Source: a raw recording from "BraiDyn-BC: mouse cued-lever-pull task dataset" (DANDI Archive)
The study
The collection links cortex-wide calcium activity to movement and to behavioural change while 25 head-fixed mice learn, over 15 sessions, to pull a lever for water after a tone. The same mice were also imaged at rest and, after training, under anaesthesia during sensory stimulation.

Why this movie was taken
It is one of the sensory-stimulation recordings, from female mouse VG1-GC#109 (VGluT1-Cre::Ai162, 139 days old), anaesthetised. GCaMP6s in excitatory neurons reports population calcium, not single cells, through the intact skull. Olfactory bulbs at top, visual cortex at bottom, left hemisphere on the left (possible rotation or mirroring is not excluded). Left panel: blue-excited fluorescence, fixed contrast. Right panel: blue minus violet dF/F, brighter = more active, from -1.9% to +22.8%, against each pixel's 25th percentile in this clip; some blood-flow signal can remain on vessels. Each frame averages 9 raw frames, about 0.3 s apart, 0 to 59.4 s, excerpted from a longer recording. Stimuli: flashing light to left eye 3.9-4.9, 30.6-31.6 and 58.7-59.7 s (cut off by clip end); white noise 13.2-14.2 and 39.7-40.7 s; right whisker pad 21.3-22.3 and 49.5-50.5 s. Scale not recorded; no behavioural video. The clip was not chosen for its content.

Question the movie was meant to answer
Does cortical activity change around each stimulus, where and when, and how does it compare with activity at other times?

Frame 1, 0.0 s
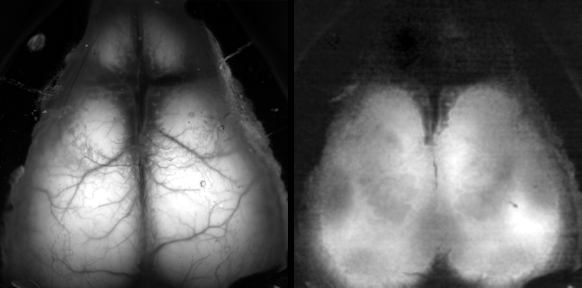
The dorsal cortex of this anaesthetised mouse is already broadly active nearly four seconds before the first listed stimulus, so this is most likely a spontaneous event. Excitatory neurons in both hemispheres carry GCaMP6s, which brightens when spiking lets calcium in. Through the skull, each point pools many cell bodies and their neuropil, and the indicator's slow decay outlasts the spikes.

Normally, thalamic relays deliver light, sound and whisker input to visual, auditory and barrel cortex, and corticocortical and callosal axons spread it further. Left-eye light and right-whisker deflection should mainly drive the opposite hemisphere; the experiment asks whether such responses stand out from ongoing activity.

Here dF/F is raised across both hemispheres, while the olfactory bulbs stay near baseline. Activity is strongest in right posterolateral cortex, probably lateral visual or neighbouring temporal areas, with a second high zone beside the midline in right frontal-parietal cortex. Posterior midline cortex, probably retrosplenial, and patches of probable somatosensory cortex are weaker. This broad, uneven pattern fits an up state, the phase of anaesthetic slow oscillation when connected neurons fire together. One frame cannot show whether it is rising, travelling or fading, and residual blood-flow signal may contribute.

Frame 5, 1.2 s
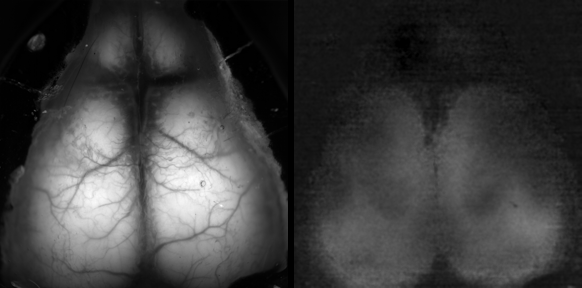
The excitatory network is falling out of its shared active state: calcium drops steadily across both hemispheres within 1.2 s, with no stimulus yet given. This settles what the first frame could not: the event was fading, which fits the end of a spontaneous up state.

The decline occurs largely in place, with no visible wavefront. Frontolateral cortex comes closest to baseline, while right posterolateral cortex and the strips beside the midline stay highest, largely because they started higher. The near-synchronous fall suggests that spiking stopped or dropped sharply almost everywhere, at or before the clip's start. The fade then mostly reflects calcium clearance and slow GCaMP6s unbinding, so silence probably arrived earlier than the signal implies.

In other work, potassium currents, synaptic depression and inhibition help end up states; these frames cannot separate them. Blood flow lagging the activity could also shape the residual signal.

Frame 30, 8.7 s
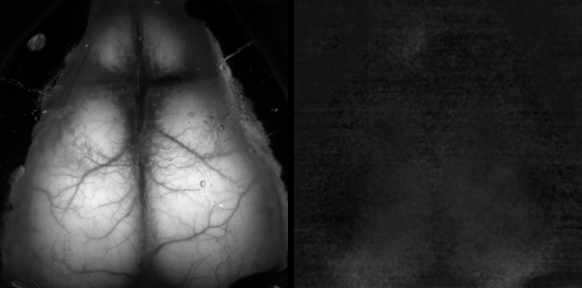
The cortex cycles between shared active and quiet states, and the left-eye flash first drives visual cortex, then probably helps ignite a larger event. The opening event faded to near baseline by 2.4 s. Excitatory neurons along the midline and in posterior cortex fired again from 2.7 s and peaked at 3.0-3.3 s, before the light, so that event is spontaneous.

The flash begins at 3.9 s. By 4.2-4.5 s right posterior cortex, probably visual, brightens again, from about 5 to 6.5%, while its left counterpart keeps falling. This fits crossed input from the left eye through the thalamus. Frontolateral cortex also rises weakly on both sides, which does not look visual.

Left visual cortex joins at 5.1 s, just after light offset. Activity then runs forward along the midline, and by 6.3 s a strong bilateral event fills posterior and midline cortex, sparing lateral cortex. Its start in visual cortex favours a flash trigger, although events recur every few seconds. In other anaesthetised mice, V1 answers light even just after a spontaneous wave, when a global wave often fails (PMC9722264), which could explain the delay. A weak frontolateral rise at 7.8 s follows, and by 8.7 s the network is nearly silent.

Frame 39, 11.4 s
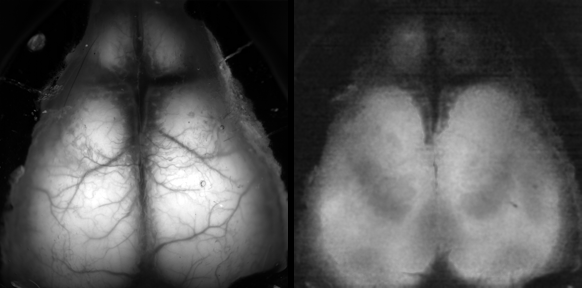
The cortex fires a large up state with no stimulus near it: the flash ended over five seconds earlier and the noise is still to come, so this event is very likely spontaneous. Excitatory neurons first fell to their quietest by 10.2 s. Frontolateral cortex then began to brighten faintly in both hemispheres at 10.5 s, frontal and lateral cortex followed by 10.8 s, and posterior cortex caught up by 11.4 s. This onset travels broadly front to back, unlike the in-place fade at the start. Recurrent excitation and long-range axons probably carry it, with callosal or shared thalamic input keeping the hemispheres together.

Frontolateral cortex, little involved at 6.3 s, now joins, while the paired, probably somatosensory patches and posterior midline again lag or respond less.

The left olfactory bulb brightened while cortex was silent, so its activity, or uncorrected blood flow, follows a separate course. Calcium from this event may still be clearing when the noise begins.

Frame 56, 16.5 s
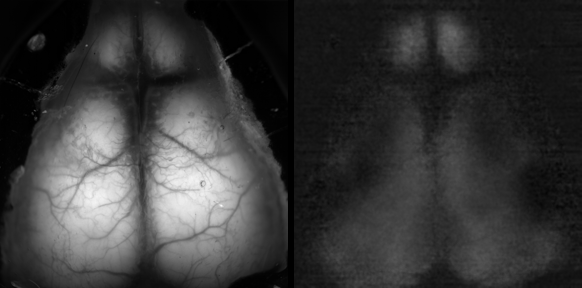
The cortex launches another shared up state within about half a second of noise onset, so the sound may well have triggered it, though its shape is not specifically auditory. The previous event had peaked at 11.7 s, strongest in left posterolateral cortex, and was still clearing at noise onset (13.2 s), with about 4% left of a 13% peak.

At 13.5 s excitatory neurons brighten first at paired spots beside the posterior midline, probably medial parietal or neighbouring hindlimb and trunk somatosensory cortex. By 13.8 s both hemispheres are active, and by 14.4-14.7 s midline and posterior cortex reach the strongest calcium level of this stretch, about 20%. Lateral and frontolateral cortex stay weak, unlike at 11.4 s.

This map resembles the event after the flash but starts in parietal, not visual, cortex, suggesting a common network mode that sound could recruit through thalamic or arousal pathways. Auditory cortex lies far laterally, so a local response could be missed. Events recurring every few seconds keep coincidence plausible.

Calcium then fades largely in place, apart from a brief, weak frontolateral rise at 15.9 s, and is near 2.5% by 16.5 s. The right olfactory bulb climbed during this event, and both bulbs stay raised as cortex fades, supporting a separate course, whether neuronal or vascular.

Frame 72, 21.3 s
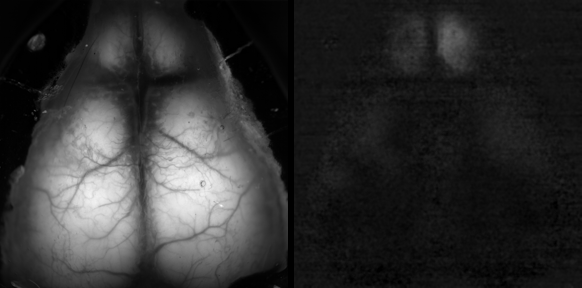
The cortex settles into its longest quiet stretch so far, then begins to stir just as the right-whisker stimulus starts. Calcium left from the noise-period event clears in place by 18.0 s. At 18.9 s excitatory neurons in frontolateral cortex activate weakly in both hemispheres, but the signal is gone by 19.8 s. This looks like a failed up state: frontolateral cortex also led the event at 10.5 s, but here recurrent excitation probably stayed too weak to recruit the rest.

At 21.3 s faint activity returns to frontolateral cortex on both sides, with an extra lateral patch on the left that could be barrel cortex, the side expected for right whiskers. The bilateral pattern also fits another spontaneous start, and onset timing cannot separate them yet.

The olfactory bulbs now diverge, the left fading while the right brightens. This strengthens the case for a course separate from cortex, though still not for a neuronal over a vascular source.

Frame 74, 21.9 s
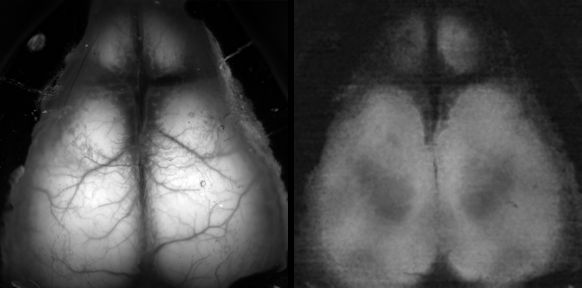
The faint activity at whisker onset has now become a full up state: within 0.6 s, still during the stimulus, excitatory neurons across both hemispheres activate. Unlike the failed start at 18.9 s, recruitment succeeds, probably because recurrent excitation passed threshold in a cortex rested by the long quiet stretch. By 21.6 s calcium is up nearly everywhere, slightly more in frontal cortex, and by 21.9 s posterior and lateral cortex have caught up. The front-first order and the inclusion of frontolateral cortex resemble the spontaneous event at 11.4 s more than those after light and sound.

The left lateral patch does not grow into a separate focus, and the paired, probably somatosensory patches respond least on both sides, weakening the case for a distinct barrel response. Whisker input could still have tipped the network over, as sensory input can in other anaesthetised preparations, but coincidence remains possible.

The olfactory bulbs change little as cortex surges.

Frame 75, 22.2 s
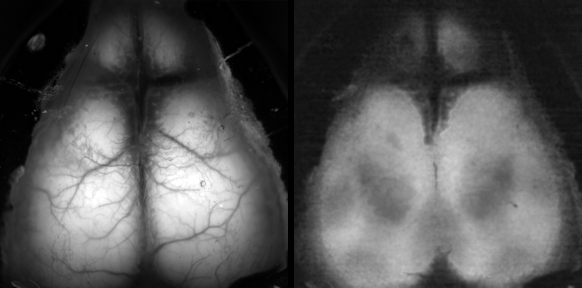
The up state is still building as the whisker stimulus nears its end: over 0.3 s, calcium climbs further across both hemispheres, almost in place. Recruitment is therefore largely complete, and the rise now reflects continued firing, calcium accumulation and GCaMP6s's slow response; these frames cannot separate them.

The gain is uneven. Excitatory neurons beside the midline, in frontal cortex and in posterolateral cortex of both hemispheres gain most. The paired, probably somatosensory patches and the posterior midline, probably retrosplenial cortex, gain less and so stand out more sharply. Their lag is thus becoming a weaker response, perhaps because weaker recurrent drive or stronger inhibition limits firing there.

A brighter left posterolateral focus lies behind the expected barrel cortex and has a broad counterpart on the right, so it is poor evidence for a crossed whisker response.

Both olfactory bulbs change no more than their usual frame-to-frame scatter, so they show no sign of following this surge.

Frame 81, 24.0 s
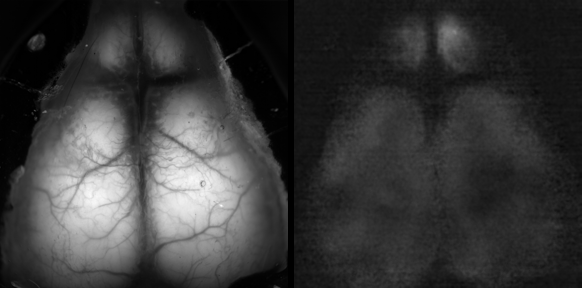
The up state ends: excitatory firing probably drops sharply around 22.5 s, just after the whisker stimulus stops at 22.3 s. Calcium holds near its 11% peak until then, falls fastest between 22.5 and 23.4 s, and is down to about 2.5% by 24.0 s. The loss occurs largely in place, as after earlier events, so stimulus offset need not have caused it; the network's own termination would look the same.

The midline strips and left posterolateral cortex stay raised longest through 23.1 s. The left focus now stands out more than its right counterpart, a modest asymmetry that keeps a crossed whisker contribution possible. Its position still fits barrel cortex poorly, however, and left posterolateral cortex also dominated the spontaneous event at 11.7 s.

At 23.7 s a frontolateral band brightens again on both sides while the rest of the cortex fades, so neurons there fire once more instead of merely clearing calcium slowly. Similar weak frontolateral rises came shortly after the peaks at 6.3 and 14.4 s, which suggests that this region escapes the shared quiet state first.

The left olfactory bulb brightens slightly as cortex quiets, while the right stays high with no clear change.

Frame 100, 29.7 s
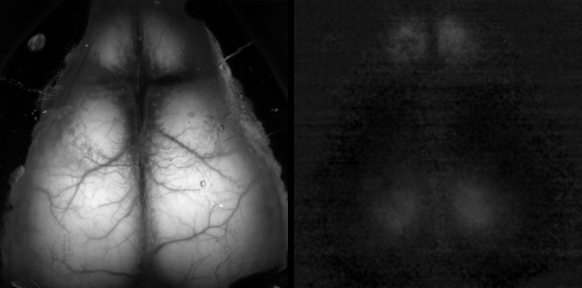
The cortex enters a deep quiet phase, makes one failed start, then begins another event at paired spots beside the midline. Calcium left from the whisker-period event clears by 24.9 s, and the cortex is darkest around 27.0 s, when most excitatory neurons are probably silent, though imperfect blood-flow correction could deepen the dip.

From 27.3 to 27.9 s frontolateral neurons activate in both hemispheres, to about 3%, but the signal is nearly gone by 28.8 s: another failed start, like that at 18.9 s. At 29.4 s a faint right focus appears, and by 29.7 s paired foci lie beside the posterior midline, stronger on the right, probably in medial parietal or neighbouring hindlimb and trunk somatosensory cortex. The noise-period event also began here. These foci precede the 30.6 s flash, so they are not light-evoked, and could contaminate any response to it. The quiet gap between the two events suggests separate local ignitions more than one travelling wave, although weak spread could be missed.

Both olfactory bulbs dim after about 24.6 s while the cortex stays mostly quiet, so their decline does not track cortical firing.

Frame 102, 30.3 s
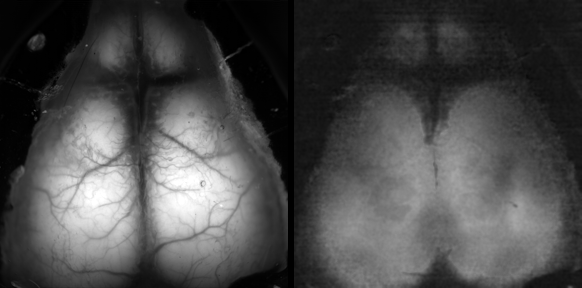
The paired foci beside the midline ignite a full up state, and they do so before the flash at 30.6 s, so this event is spontaneous.

By 30.0 s excitatory neurons are active forward along the midline and outward into posterolateral cortex on both sides, while lateral and frontolateral cortex are still quiet; by 30.3 s these join too. This back-to-front, medial-to-lateral order reverses the spread at 10.5 s, so up states here have more than one starting zone. Recurrent and long-range excitation probably carry the recruitment, perhaps helped by the preceding long silence.

Posterolateral cortex now leads, most sharply on the right, whereas the starting zones are only moderate and posterior midline stays weak: starting first does not mean firing most. Right-sided dominance before the light means similar asymmetry during the flash would be poor evidence of crossed visual input.

The olfactory bulbs change little.

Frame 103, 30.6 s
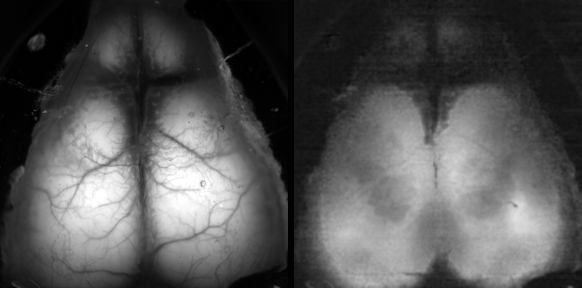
The spontaneous up state keeps building as the flash begins, so light reaches a cortex already strongly active. Over 0.3 s calcium climbs in both hemispheres, almost in place: recruitment is largely over, and the rise probably combines continued firing with GCaMP6s's slow response. This frame probably spans the first 0.3 s of light, little time for a retinal signal to reach cortex and raise calcium.

Excitatory neurons gain most at the right posterolateral focus, which was already leading before the light, then beside the midline, in posterior cortex and in frontal cortex. Posterior cortex, where primary visual cortex should lie, gains about four percentage points on both sides alike, so no crossed light response stands out yet. The paired, probably somatosensory patches and posterior midline gain less and stand out again, as at 22.2 s. Events starting at opposite ends thus converge on similar maps, probably shaped by fixed connectivity or local excitability.

Both olfactory bulbs stay within their usual scatter while cortex climbs.

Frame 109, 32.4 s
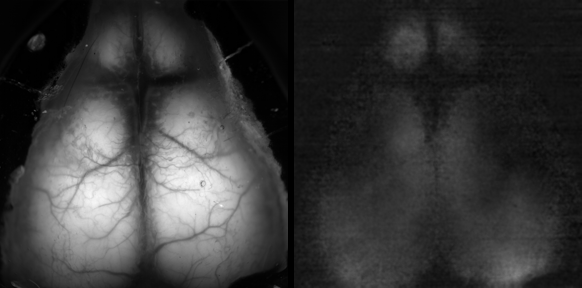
The up state collapses while the flash is still on, but right posterior cortex stays active, a good sign of a crossed visual response. In most areas calcium peaks by 30.6-30.9 s, then falls fastest between 30.9 and 31.8 s, so firing probably dropped sharply soon after the peak. Frontolateral cortex empties first, the midline strips later. Light therefore did not prolong the shared state, perhaps because potassium currents and synaptic depression had already built up.

The leading right posterolateral focus fades with the rest. Excitatory neurons at the right posterior edge, probably visual cortex, instead stay stronger than their left counterpart from 30.9 s and remain raised at 32.4 s, 0.8 s after light offset (about 8 against 5%). Just before the light the left side was, if anything, slightly higher. The first flash drew a similar right-sided signal at 4.2-4.8 s, and the noise and whisker events did not. Because this site lies behind the pre-flash focus, my caution about right-sided asymmetry applies less here, although slow local decay remains possible. In other anaesthetised mice too, V1 answers light soon after a spontaneous wave without a new wave spreading (PMC9722264).

The left olfactory bulb brightens as cortex quiets, while the right does not.

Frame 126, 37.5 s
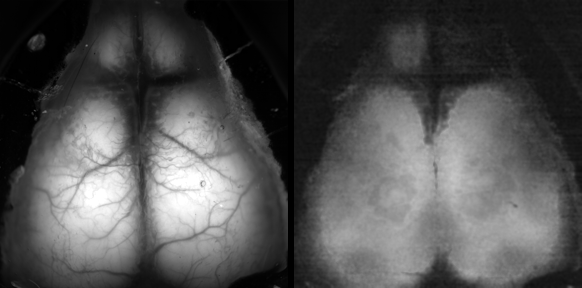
The cortex makes two more failed starts, falls silent, then ignites a full spontaneous up state: light ended at 31.6 s and the noise is still to come. At 33.0-33.3 s excitatory neurons in frontal and lateral cortex activate weakly on both sides, but calcium clears by 34.2 s; at 35.1 s frontolateral cortex tries again, even more weakly. The right posterior edge stays raised to about 34.8 s, supporting prolonged crossed visual activity, though slow decay or blood flow could contribute.

Cortex is near its darkest at 36.6 s, when a faint left focus appears, with a weaker right counterpart, overlapping the paired zone beside the midline that started the 29.7 s event. By 36.9 s activity spreads from both sides to the midline and posterior cortex while frontolateral cortex is still quiet; frontal and lateral cortex join by 37.5 s. The left starting zone is then a bright centre inside a dimmer ring. A region that often responds weakly in full events can therefore start one, in this case with the left side leading. Paired posterior patches, probably visual cortex, lag or respond less on both sides, so fatigue from the flash alone is unlikely.

The left olfactory bulb stays raised through cortical silence and surge, again following its own course.

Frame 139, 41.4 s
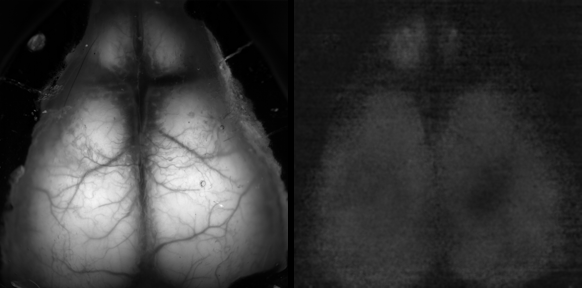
The cortex re-ignites before its up state has cleared, and the noise then meets a network that is already collapsing. By 38.1 s calcium has dropped, most in lateral and posterior cortex, and the left starting focus is gone, so it helped start the event without sustaining it. Right posterolateral cortex brightens from 38.4 s, and by 38.7 s excitatory neurons also surge beside the midline in frontal cortex. The event peaks at 39.3 s as the largest so far. Posterolateral dominance shifts within it: the right leads at 39.0 s, the sides match at 39.3 s, before the noise, and the left is slightly ahead at 39.6 s because the right falls sooner.

Noise runs from 39.7 to 40.7 s, yet the fall that began just before it continues throughout, largely in place, to about 2.6% by 41.4 s. Only a faint frontolateral rise interrupts it at 40.8 s, like those after earlier events. No new shared event appears, unlike with the first noise, which weakens the case that sound triggered that event; alternatively, this prolonged firing left the network refractory. In other mice, stimuli within about 2 s of a spontaneous wave often fail to evoke one (PMC9722264). Far-lateral auditory responses could still be missed.

The right somatosensory patch ends darkest, from earlier silencing or residual blood flow. The left olfactory bulb stays raised.

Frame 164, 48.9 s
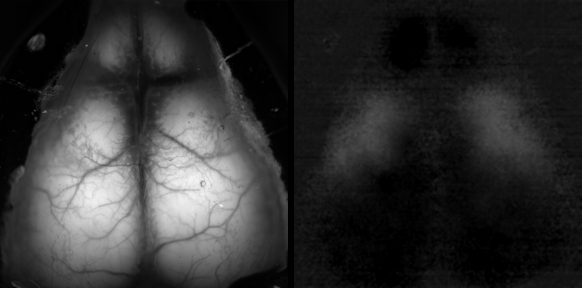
The cortex goes through its longest quiet stretch yet, makes a failed frontolateral start, then starts again in the same place before the whisker stimulus at 49.5 s, so this activity is spontaneous. Calcium left from the noise-period collapse clears by about 42.6 s; a faint spot in the left somatosensory patch fades without recruiting neighbours, as do faint paired frontal spots at 44.1 s. The long silence probably reflects slow recovery from the prolonged double event, through potassium currents and synaptic depression.

At 46.5 s frontolateral neurons activate on both sides, reach about 5% at 46.8-47.1 s and are back near baseline by 48.3 s, the strongest failed start so far. A small right spot close to the zone where the 29.7 and 36.6 s events began flickers at 47.7-48.0 s but recruits nothing. By 48.9 s frontolateral cortex is active again at the same strength as before. Excitatory neurons in midline and posterior cortex stay silent, with posterior signal darker than at 43.8 s, so the event remains confined. It could fail, as it just did, or spread, as at 10.5 s; either would complicate any whisker response.

The left olfactory bulb dims from about 41.5 s and the right later, with cortex mostly quiet, so neither decline follows cortical firing.

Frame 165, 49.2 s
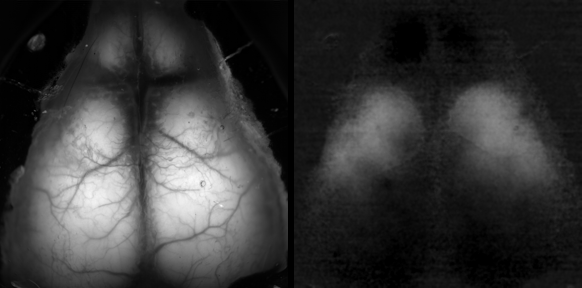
The frontolateral start is now growing instead of failing, and it does so before the whisker stimulus at 49.5 s, so this recruitment is spontaneous. Within 0.3 s, calcium climbs in the neurons already active on both sides, and activity spreads medially into frontal cortex, probably motor areas, stopping short of the midline. It also reaches a little way backward into lateral, probably somatosensory cortex.

Posterior cortex has barely changed, and a small spot in the left somatosensory patch stays dark. This front-first order repeats the 10.5 s event, with local recurrent excitation probably carrying the spread and callosal or shared thalamic input keeping the hemispheres together. The sharp rear edge on the right follows a large vessel, so it may be partly optical.

Whisker input will therefore meet a network already igniting, and later spread could not be credited to it from timing alone. Both olfactory bulbs stay low, the left more so, without joining the rise.

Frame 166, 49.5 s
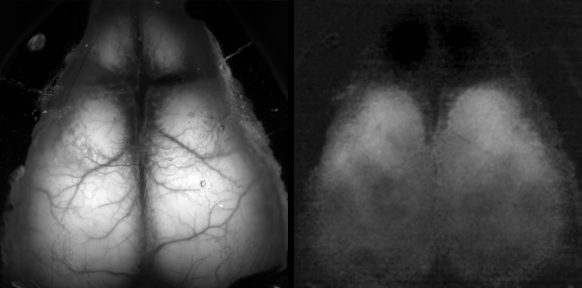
The frontolateral start has become a full up state: within 0.3 s excitatory neurons throughout posterior cortex, nearly silent at 49.2 s, activate in both hemispheres. Frontal neurons fire further and recruitment now reaches close to the midline. Front still leads back, as at 10.5 s, but posterior cortex rises broadly, with no wavefront resolved. Either the wave crosses it within one frame, or long-range axons or shared thalamic input recruit it almost together.

The frame may include the first moments of whisker input, which can reach barrel cortex within tens of milliseconds in other work. Yet the rise is bilateral, with no new left focus; the bright left lateral strip was active beforehand. Whisker input might have hastened the spread, but the event needs no sensory trigger.

The paired, probably somatosensory patches lag again, now on both sides, consistent with weaker recurrent drive or stronger inhibition there. Both olfactory bulbs remain low, too close to the display's floor to show whether they changed.

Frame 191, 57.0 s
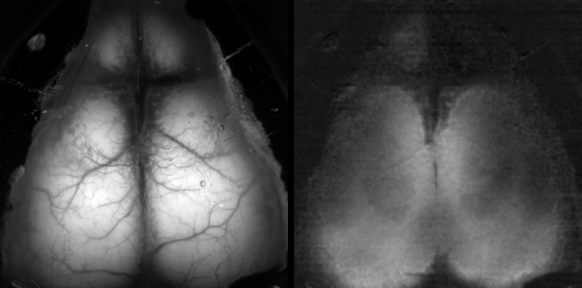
The whisker-period up state burns out, and after a silence the cortex starts another that is spontaneous: it begins along the midline at 55.5 s, five seconds after the whiskers stopped and before the 58.7 s flash.

By 50.7 s activity has shifted from frontolateral cortex to the midline strips and posterolateral cortex, slightly stronger on the left. That crossed-side focus also followed the first whisker stimulus, but left posterolateral cortex led without one at 11.7 s, so it remains weak evidence. At 51.0 s frontolateral cortex brightens again on both sides while the rest fades, the same rebound that followed the peaks at 6.3, 14.4 and 22.2 s. Calcium is down to a quarter of its peak by 51.9 s and mostly gone by 52.8 s.

The new event recruits excitatory neurons in midline and posterior cortex, peaks at 56.4 s and involves lateral cortex less, broadly the map I linked to light and noise. The network can produce it unaided, so the map alone cannot identify an evoked response. Where it starts may say more: in midline cortex here, in visual cortex after the first flash. By 57.0 s calcium is already falling, so the flash may meet residual signal.

The left olfactory bulb recovers and brightens while the right darkens later, suggesting the bulbs follow a staggered slow rhythm, neuronal or vascular.

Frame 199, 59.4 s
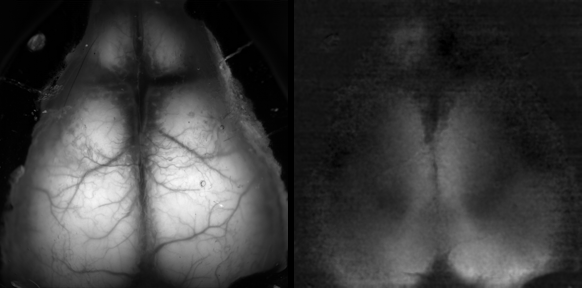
The left-eye flash now drives the clearest sensory response of the clip, probably because it reaches a cortex that has nearly gone quiet. Before the earlier event had cleared, excitatory neurons in frontal cortex fired again on both sides at 57.6 s, and by 57.9 s a right lateral patch, perhaps barrel or neighbouring auditory cortex, joined them. This pre-flash, spontaneous event faded to about 2% without spreading.

Light begins at 58.7 s. By 59.1 s right posterior cortex, probably visual, is active almost alone, rising from about 2 to 6% while its left counterpart stays near 2%, as expected for crossed input through the thalamus. By 59.4 s the midline strips and left posterior cortex join, while lateral cortex stays quiet. Visual output through corticocortical and callosal axons probably recruits them, though shared thalamic or arousal input could too.

The first flash was followed by the same sequence, right visual cortex, then the left and the midline, but it took about a second there, perhaps because a spontaneous event had just passed. In other mice with slow waves, light-evoked waves also start in visual cortex (PMC9722264). The repeat makes the 6.3 s event more plausibly flash-triggered.

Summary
The anaesthetised cortex alternates between shared active and quiet states. Excitatory neurons probably recruit one another through recurrent and long-range axons, while thalamic or callosal links keep the hemispheres together. Potassium currents, synaptic depression or inhibition probably then end the firing, and calcium fades largely in place.

The movie opens on a fading event (0.0 s). A moderate event peaked at 3.0-3.3 s and large ones at about 6.3, 11.7, 14.4, 22.2, 30.6, 37.8-39.3, 50.1 and 56.4 s, mostly separated by near-silence. They began in several places: frontolaterally (10.5, 21.3, 48.9 s), beside the posterior midline in probable parietal or medial somatosensory cortex (13.5, 29.7, 36.6 s), along the midline (2.7, 55.5 s) and in visual cortex (5.1, 59.1 s). Frontolateral starts at 18.9, 27.6, 33.3, 35.1 and 46.8 s failed to spread.

Two broad maps recurred: whole-cortex events with weak somatosensory patches and posterior midline, and midline-posterior events with weaker lateral cortex (6.3, 14.4, 56.4, 59.4 s). The olfactory bulbs changed on their own slower course.

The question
Partly answered. Light gives the best evidence. All three left-eye flashes were followed by extra activity in right posterior cortex, probably visual: at 4.2-4.8 s while the left side fell, from 30.9 s while the shared event collapsed, and almost alone at 59.1 s. After the first and last flashes, left visual and midline cortex then joined (5.1-6.3 and 59.4 s). The same right-sided response followed both flashes in a recording from this mouse a day earlier.

Noise was followed by a broad event once (from 13.5 s) and only by decline the second time (39.7-41.4 s), with no distinct auditory response; far-lateral cortex is poorly seen. The first whisker stimulus coincided with a new event (21.3 s); the second met one already starting (48.9 s). Neither gave a convincing left barrel focus. In this clip alone, event starts near stimuli are not clearly more frequent than chance, because spontaneous events recur every few seconds and match or exceed the evoked ones. In the earlier recording, both noise bursts and both whisker stimuli were followed by events within about 0.6 s, which makes triggering more plausible.

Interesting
1. Recent cortical history may gate sensory responses. Light spread from a nearly quiet cortex (59.1 s), spread late after one spontaneous event (3.9 s) and stayed local during another (30.6 s); noise failed after prolonged firing (39.7 s). In other mice, stimuli within about 2 s of a spontaneous wave often evoke no new wave, though V1 still responds (PMC9722264). Confidence: moderate. Test: deliver many stimuli at defined delays after up states, with electrophysiology.

2. Up states start in different places yet can converge on similar maps (22.2, 30.6 s), suggesting that connectivity or excitability shapes the final pattern more than origin does. Confidence: high for multiple origins, low for cause. Test: classify many events with faster imaging, then ignite or silence candidate sites optogenetically.

3. Frontolateral cortex often brightens again about 1-1.5 s after a large event peaks, while the rest fades (7.8, 15.9, 23.7, 40.8, 51.0, 57.6 s). It may recover excitability first. Confidence: high for the pattern, low for cause. Test: probe regional excitability with brief optogenetic pulses after each event.

4. The olfactory bulbs fluctuate slowly and sometimes in opposite directions: the right was brighter at 21.3 s, the left at 41.4 and 59.4 s. These swings also appear in the blue-excited fluorescence alone, so the blood-flow subtraction did not create them, which weakens a purely vascular cause. Nasal airflow or local activity could contribute. Confidence: high that they diverge from cortex, low about source. Test: record respiration and bulb spiking together, and block each nostril in turn.

